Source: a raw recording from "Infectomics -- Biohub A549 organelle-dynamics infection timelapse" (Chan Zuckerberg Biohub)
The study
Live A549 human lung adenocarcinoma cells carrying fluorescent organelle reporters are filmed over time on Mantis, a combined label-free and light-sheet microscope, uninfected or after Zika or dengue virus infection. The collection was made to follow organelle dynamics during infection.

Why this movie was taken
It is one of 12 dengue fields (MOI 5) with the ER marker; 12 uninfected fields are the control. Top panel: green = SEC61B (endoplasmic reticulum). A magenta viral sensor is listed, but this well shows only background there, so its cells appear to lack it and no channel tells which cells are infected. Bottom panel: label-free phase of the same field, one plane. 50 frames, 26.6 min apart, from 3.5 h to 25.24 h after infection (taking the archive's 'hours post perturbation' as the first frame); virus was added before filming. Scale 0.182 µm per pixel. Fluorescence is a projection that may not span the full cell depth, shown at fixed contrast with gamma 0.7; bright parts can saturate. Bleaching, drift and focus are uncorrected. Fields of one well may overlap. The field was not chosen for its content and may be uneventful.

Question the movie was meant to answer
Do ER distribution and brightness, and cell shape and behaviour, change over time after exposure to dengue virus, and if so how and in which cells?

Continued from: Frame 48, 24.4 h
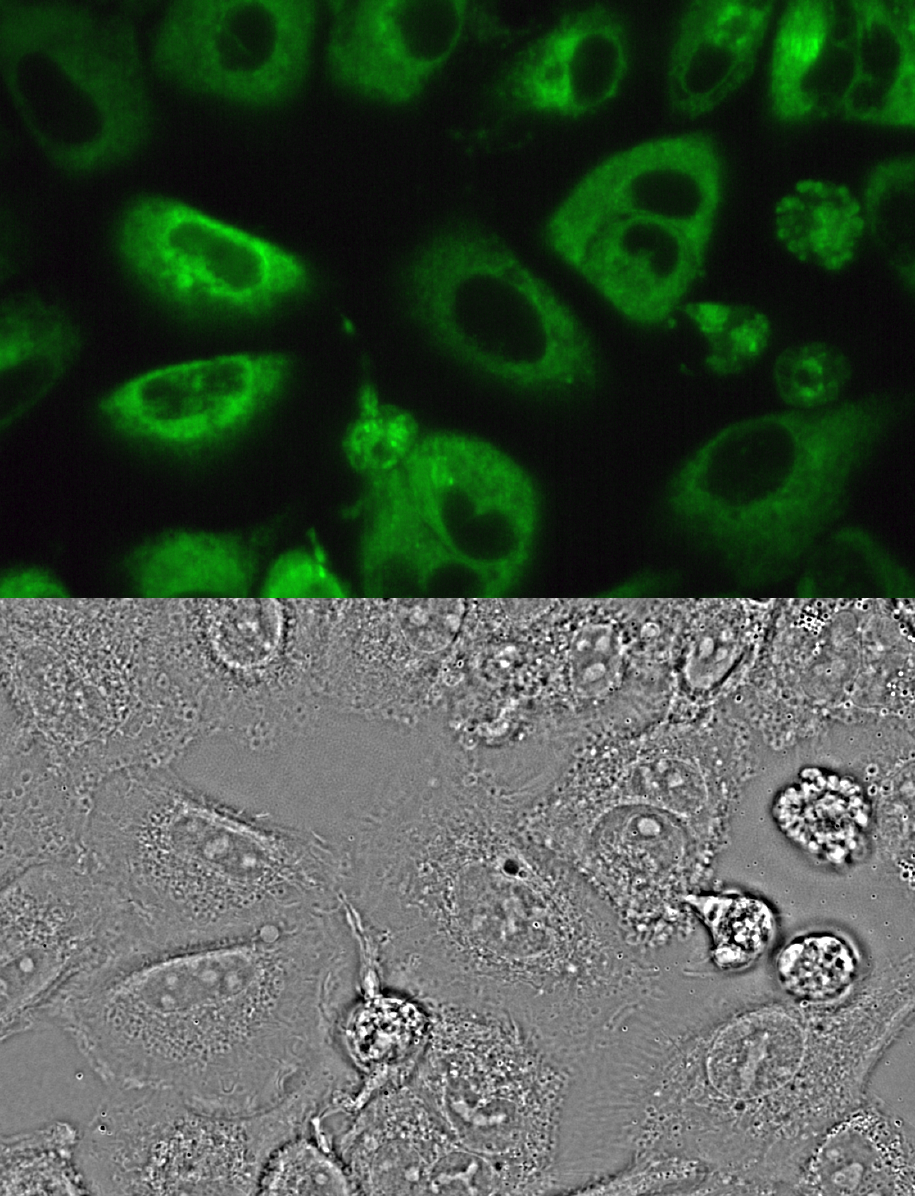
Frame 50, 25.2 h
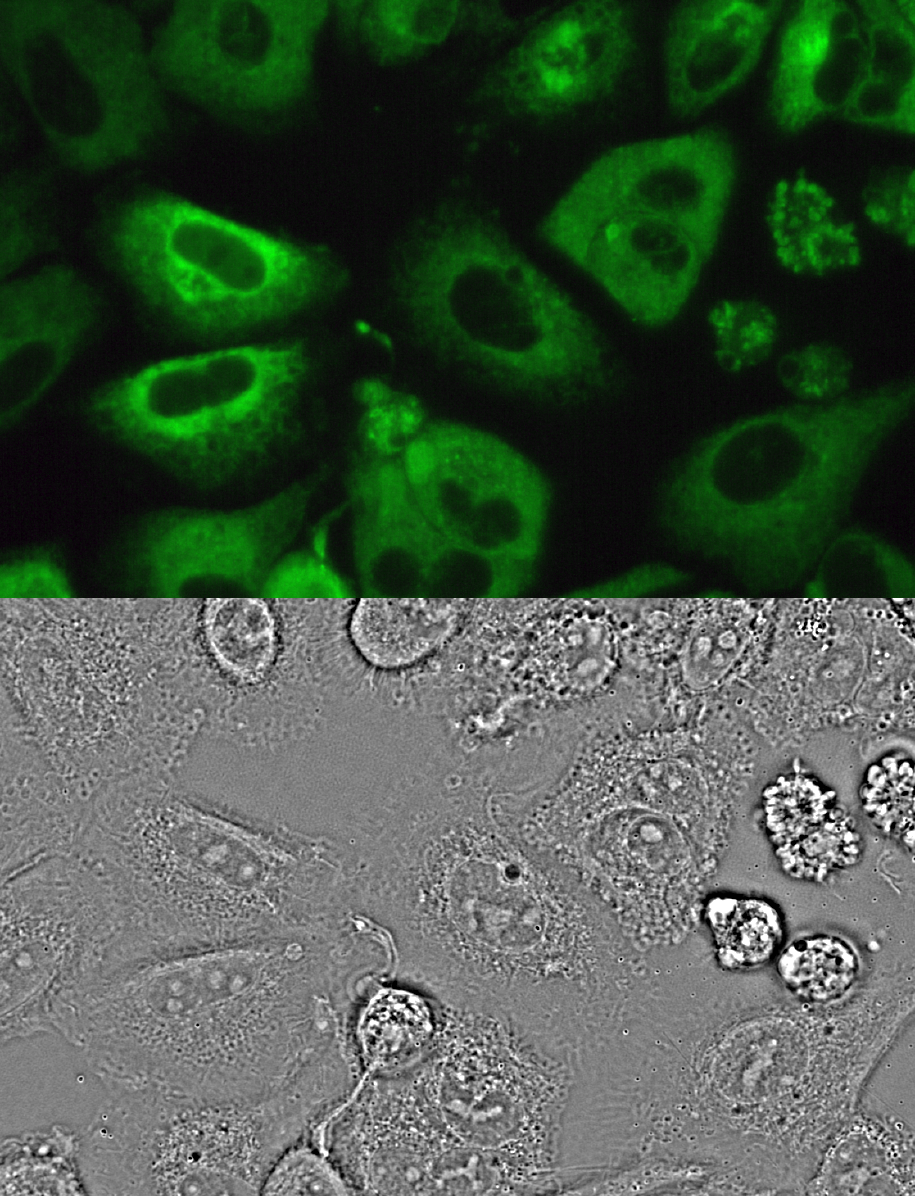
Death continues among the right-hand cells. A cell at the field's right edge, still spread with a clear nucleus at 24.4 h, is a blebbing ball by 25.2 h, the seventh collapse with apoptotic morphology. The cell that collapsed before it elongates as its SEC61B separates into beads, probably ER caught in blebs.

The former spindle stays round while its upper process recoils into a curled, beaded stub, so the process was probably a strained tether, which further favours death over recovery. A cell at the top edge pulls into a smooth body with retraction fibres; mitosis or early death remains possible.

Both left-hand cells regain a lacy peripheral ER yet keep bright perinuclear ER, so this gathering is not merely an effect of the high focal plane. One knot encloses an ER-poor pocket, possibly the Golgi. Dengue remodelling is possible there, but most survivors lack it. The late deaths are the clearest change: three uninfected fields show no collapse over the same hours, so dengue exposure is their likeliest cause, although which of these cells were infected is unknown.

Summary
SEC61B marks the continuous ER, where proteins, including dengue's polyprotein, are made. From 3.5 to 8.4 h the A549 cells crawled, ruffled and probably took up fluid by macropinocytosis, and their ER followed protrusions and retractions. Three cells divided (9.3–10.2, 12.4–12.8 and 15.0–15.9 h). Their ER cleared the probable spindle region where this was visible, then rimmed the daughter nuclei within one or two frames. No completed division was seen after 15.9 h, whereas cells in three uninfected fields kept dividing beyond 20 h.

Seven cells collapsed with apoptotic morphology, first seen at 13.3, 16.8, 17.3, 21.2, 21.7, 23.9 and 25.2 h. Most were still spread one frame earlier; blebbing then broke their ER into lobes or beads, probably through actomyosin contraction. The spindle-like re-extension of one at 23.5 h did not last, and the final collapse has only one frame. Most survivors stayed spread with intact nuclei.

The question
The movie answers partly. Behaviour clearly changes: motility and division dominate early, and all seven collapses come at or after 13.3 h. The three uninfected fields, all from one well, show no collapse over the same hours. Another dengue field of this well loses at least four cells from 18.6 h, and one in another well loses many from about 12.8 h. Dengue exposure is therefore the likeliest cause, though infection of individual cells here is unknown.

ER layout changes in some cells, without a shared pattern. The upper-left gap-edge cell packed ER beside its nucleus from about 11.0 to 20.3 h, then dispersed it and survived. The two left-hand cells concentrated ER around their nuclei earlier than the late knots suggest: the ratio of perinuclear to peripheral SEC61B rose from about 1.5 to 2 by roughly 15 h in one and 18.6 h in the other, and stayed there. Flaviviruses, including dengue, can concentrate ER in perinuclear replication compartments (PMC10754076), but some uninfected cells also have bright perinuclear ER, and these cells could be uninfected. Dying cells showed no consistent ER warning. Field-wide dimming, about 45% against 25–40% in the uninfected fields, is mostly bleaching; the central cell lost more, from 15.9 h, partly through focus. The loss at 23.9 h was optical.

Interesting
1. Compact SEC61B-bright bodies came and went in one daughter (10.6 h to her death, absent near 17.5 h) and in the non-dividing lower cell (from 18.1 h, still recurring at 25.2 h). They could be stacked ER from reporter overexpression (PMC2737311), or viral remodelling. The observation is firm, the cause open. Test with correlative electron microscopy, dsRNA or NS3 staining, and low-expression reporter lines.

2. The central cell carries a single phase-dark vesicle, traceable in every frame from 3.5 to 25.2 h and about 2–3 µm wide, matching a hole in SEC61B. Such persistence argues against a macropinosome, and its darkness, beside phase-bright nucleoli, against a lipid droplet; a lysosome-derived vacuole is likelier. A similar long-lived vesicle sits in an uninfected cell, so dengue is not needed. Test with dextran pulse-chase, LAMP1 and a neutral-lipid dye.

3. ER folds appear to cross a nucleus in the upper-right daughter pair by 14.6 h, and a partitioned nucleus remains at 25.2 h. Membrane trapped during rapid envelope re-formation could produce lobed nuclei, although the parent's nucleus was already indented. Confidence is low to moderate, because projection can mimic crossing. Test with lamin and chromatin markers imaged in three dimensions through mitosis.

